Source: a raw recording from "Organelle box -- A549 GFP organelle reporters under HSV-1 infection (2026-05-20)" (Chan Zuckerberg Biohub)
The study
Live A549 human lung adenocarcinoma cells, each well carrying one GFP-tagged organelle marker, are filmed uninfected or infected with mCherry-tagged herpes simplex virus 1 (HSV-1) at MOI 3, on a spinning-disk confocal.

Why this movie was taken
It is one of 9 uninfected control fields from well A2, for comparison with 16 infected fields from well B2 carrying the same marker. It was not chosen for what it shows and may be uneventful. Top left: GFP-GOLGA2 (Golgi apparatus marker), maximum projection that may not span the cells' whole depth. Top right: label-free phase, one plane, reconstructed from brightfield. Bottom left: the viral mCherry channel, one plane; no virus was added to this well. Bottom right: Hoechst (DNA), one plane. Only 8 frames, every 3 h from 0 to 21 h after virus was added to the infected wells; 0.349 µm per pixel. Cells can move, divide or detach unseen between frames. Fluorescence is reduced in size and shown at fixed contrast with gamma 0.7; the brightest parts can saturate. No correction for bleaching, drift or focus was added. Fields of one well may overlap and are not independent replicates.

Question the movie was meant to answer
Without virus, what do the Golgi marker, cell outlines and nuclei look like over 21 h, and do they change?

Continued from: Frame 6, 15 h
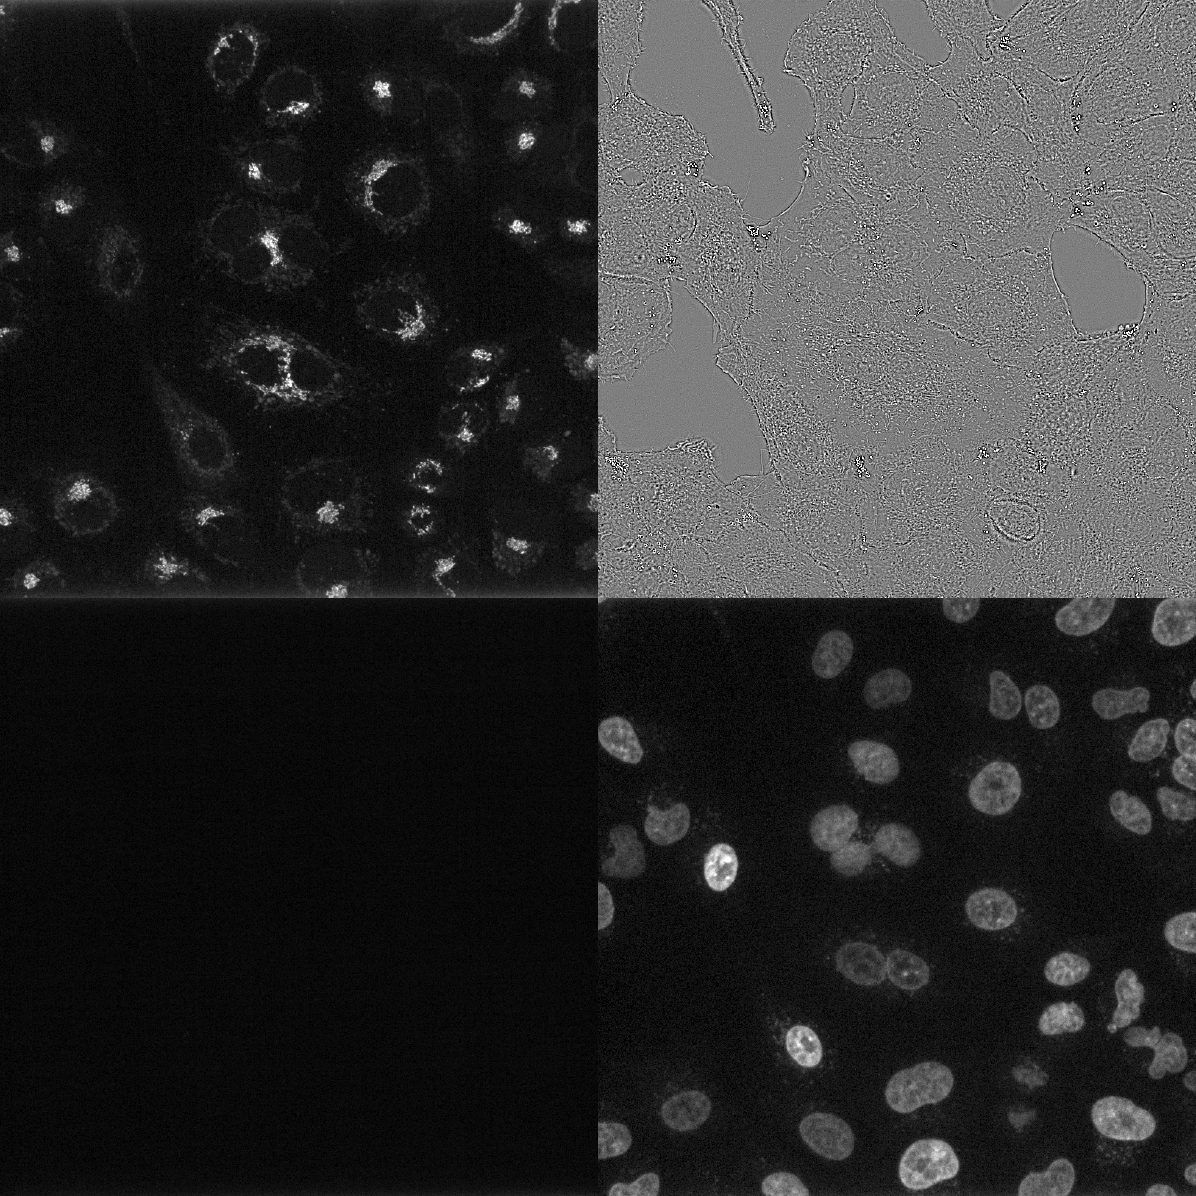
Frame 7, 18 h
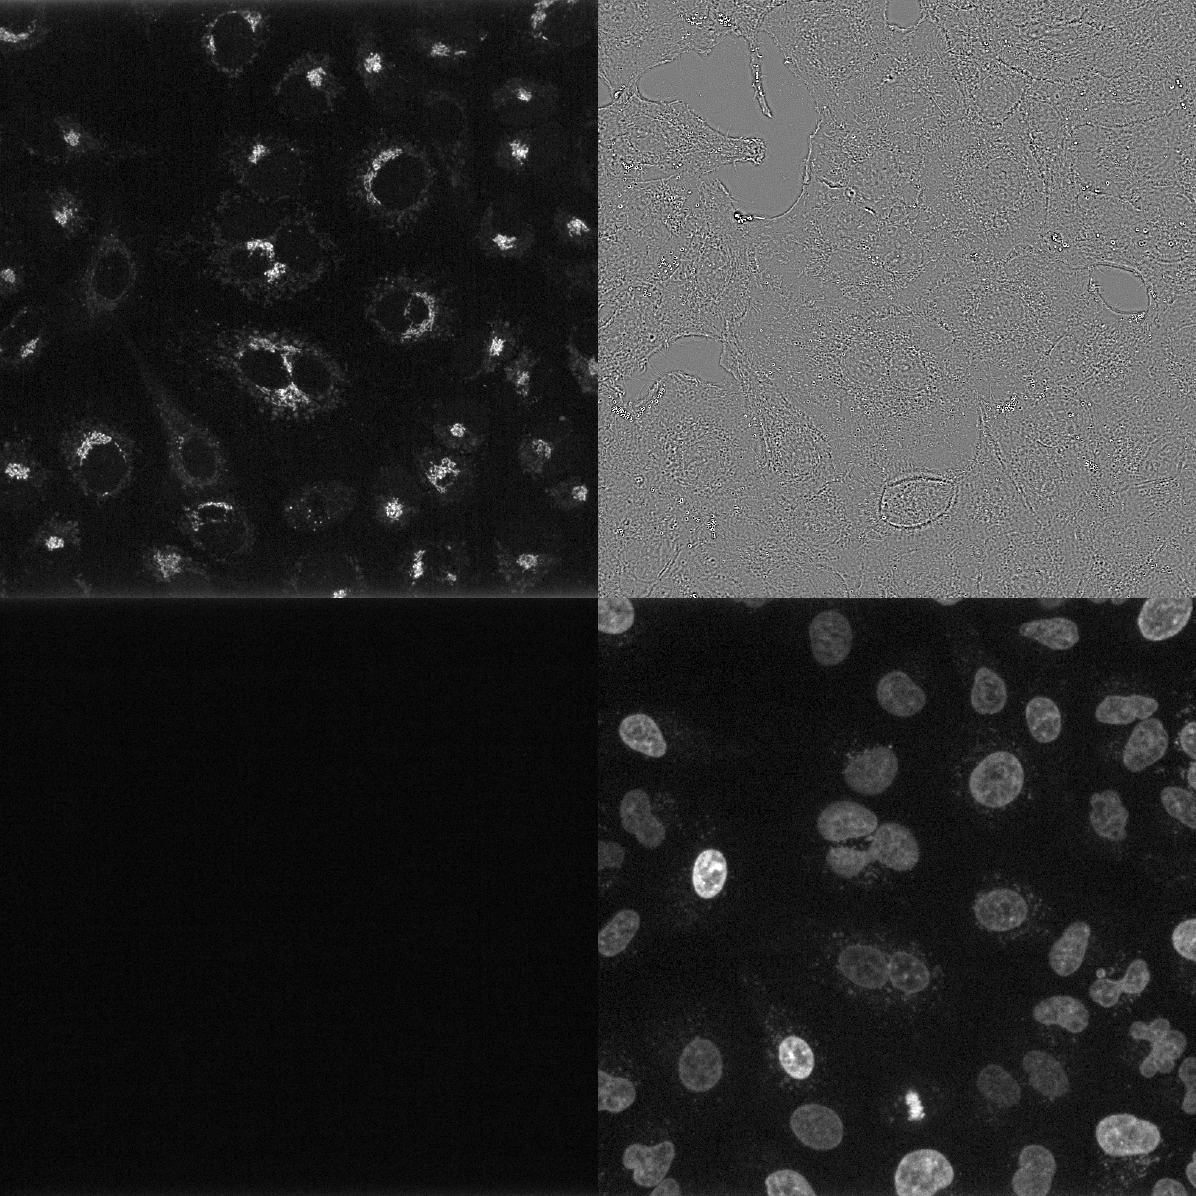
Division continues while the open substrate fills, and the Golgi again follows the cell cycle. Near the lower edge, a cell that had a large interphase nucleus and compact ribbon has rounded up. Its chromosomes now form one dense plate, fitting metaphase seen edge-on, and its GOLGA2 is reduced to scattered puncta over a haze. In the neighbour caught in anaphase or telophase at 15 h, both daughters have decondensed nuclei; one has regained a compact GOLGA2 cluster, while the other's fragments have joined only into a looser mesh over the nucleus. Sister Golgi can therefore be at different stages of reassembly up to 3 h later.

The three clustered nuclei have enlarged but remain around one shared Golgi, now two linked clumps, strengthening the case for failed cytokinesis. The misshapen nuclei and satellite body also persist without obvious death.

The enclosed gap has shrunk again, and cells are advancing into the left-hand channels. GOLGA2 follows the nuclear rim in several flat interphase cells, including one near the left edge that was compact before, and a lobed nucleus at the lower edge has separate GOLGA2 clusters on either side, so a spread or divided Golgi is not virus-specific. mCherry stays dark.

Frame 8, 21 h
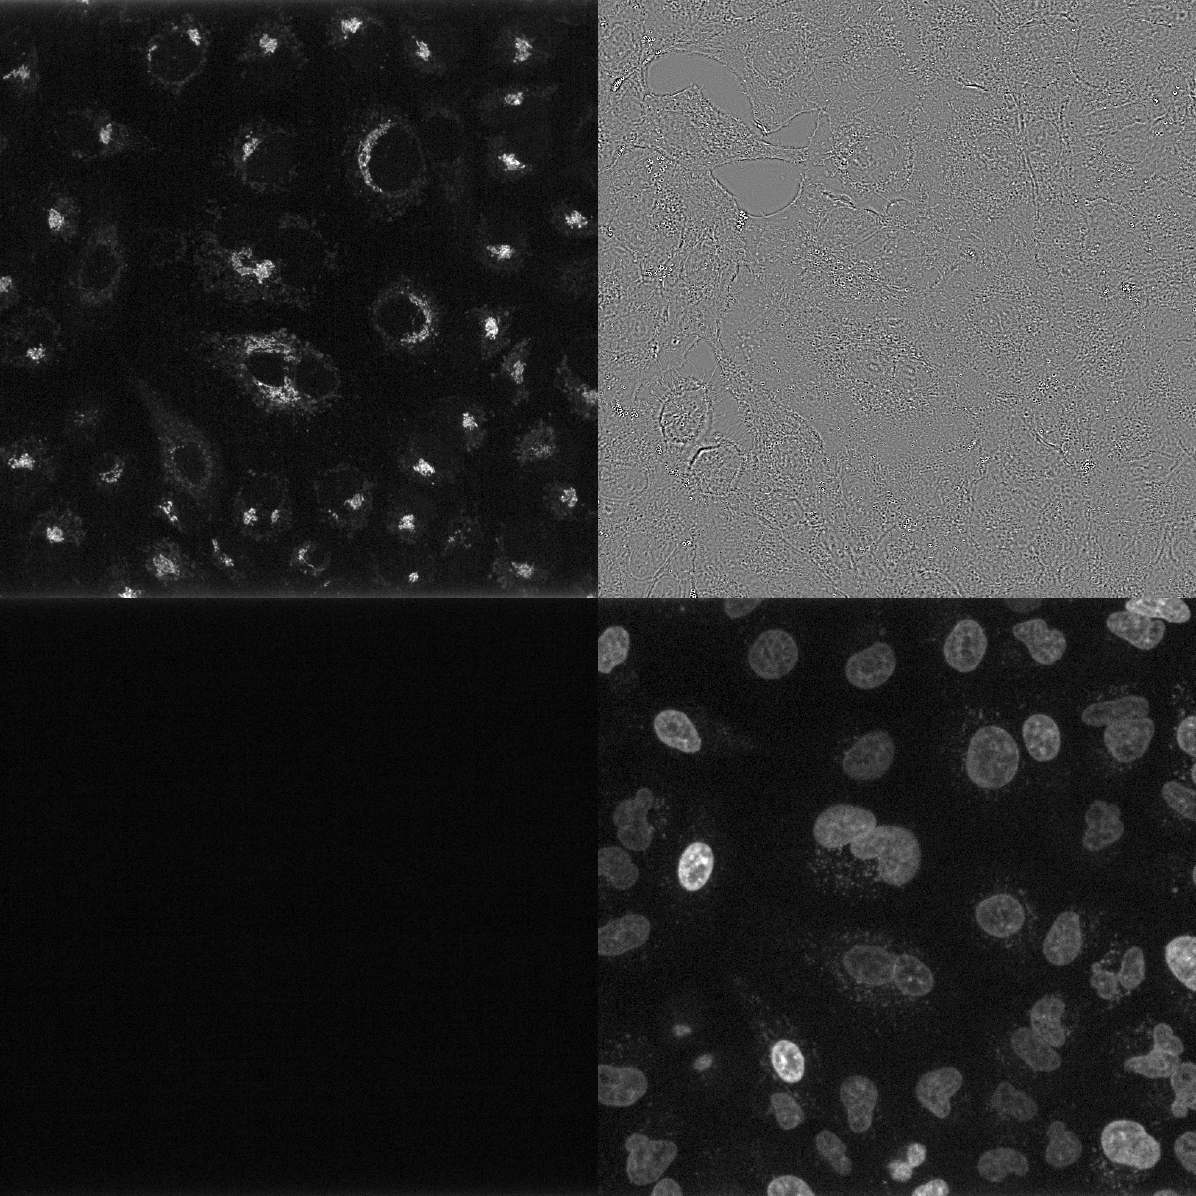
The islands are closing into a near-continuous sheet while cells keep dividing. The enclosed gap has closed, and a process from the left-hand island has crossed the upper channel, leaving only small pockets.

The metaphase cell has probably exited mitosis: two indented nuclei now flank its plate, and their GOLGA2 has recollected into dense clusters, two of them in one daughter. Near the left edge, the flat cell with GOLGA2 around its nuclear rim is replaced by two rounded daughters with small chromatin masses. One has a Golgi arc and the other only faint signal, so reassembly may be uneven, or the fainter daughter may sit above the imaged depth. A second rim-Golgi cell, lower down, has also probably become a pair. At the lower edge, a large bright nucleus has given way to small dense chromatin bodies, one joined pair bordered by a thin Golgi arc, as in a cell just leaving mitosis. The lobed nucleus flanked by two Golgi clusters has probably become two, one with a compact Golgi and one with scattered fragments. Some spread or split Golgi may therefore be G2 ribbon unlinking, known to precede mitosis (PMC9263219), though other rim-Golgi cells stayed in interphase.

The three clustered nuclei now overlap but still share one Golgi, with Hoechst specks gathered beside it, probably lysosomes. The lower binucleate and Hoechst-bright cells have not divided in 21 h. mCherry stays dark, so all this Golgi variation arose without detectable virus.

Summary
These A549 cells couple Golgi organisation to migration and division. In interphase, GOLGA2 (GM130) mostly marks a compact ribbon beside the nucleus, where microtubules and dynein are known to gather it. From 0 to 6 h, cells migrated and sealed the channels between islands; ribbons changed position around nuclei, and one two-part Golgi partly recollected before that cell divided. A cell at the lower border had probably rounded for mitosis by 6 h, and condensed chromosomes were first seen at 9 h: a migrating cell rounded up and lost its ribbon, while another at the border kept a few GOLGA2 puncta. A cell with GOLGA2 puncta at 12 h had probably produced two daughters with compact Golgi by 15 h, when a late-mitotic cell on the opposite side carried fragments around both chromatin masses. By 18 h one of that pair had a compact Golgi and the other a looser mesh; another cell was then in metaphase, and its probable daughters had dense clusters by 21 h. Nuclei in the field rose from just under 30 to just over 50, partly through division and possibly immigration, as open substrate fell from about 40% of the field to about 2%. A few nuclei became abnormal, but no cell clearly died.

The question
The movie answers this clearly for this field, but only partly for uninfected A549 cells generally. Without virus, most interphase cells keep a compact juxtanuclear Golgi from 0 to 21 h. Mitotic cells disperse it and largely rebuild it within about 3 h (9 to 21 h), not always equally in both daughters, and some flat or binucleate cells spread it around the nucleus without dividing (from 6 h to 21 h). Cells change from separate islands to a near-confluent sheet, rounding only around division. Most nuclei remain smooth or lobed, with a few misshapen ones from 12 h. Hoechst dims over time even in cells that do not divide, so dimming alone is not DNA loss. mCherry stays at its starting background throughout. Scattered Golgi or cell rounding alone therefore cannot indicate infection. One field, 3 h gaps and single-plane Hoechst prevent firm rates or lineages.

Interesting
The upper binucleate cell rounded at 12 h; by 15 h three touching nuclei surrounded one Golgi, persisting to 21 h. This suggests multipolar division with failed cytokinesis, with a shared centrosome cluster perhaps gathering one ribbon. I am moderately confident; imaging every few minutes with centrin, tubulin and membrane markers would test it.

Two cells with small, Hoechst-bright nuclei (about 130 to 160 µm², hardly growing) and only faint, diffuse GOLGA2 stayed undivided and alive for 21 h, joined by a thin process around 6 to 12 h. They could be quiescent or senescent sisters, or retain more dye through weak efflux. I am sure of the persistence, not the cause; Ki-67, p21, an ABCG2 inhibitor and endogenous GM130 staining would help.

One cell in the upper central island changed from compact to rim-spread Golgi as its nuclear area grew from about 190 to 340 µm², without dividing by 21 h. This could reflect prolonged G2, cell flattening or Hoechst phototoxicity. Confidence in the cause is low; a FUCCI reporter, γH2AX staining and dye-free, low-light controls would separate these.

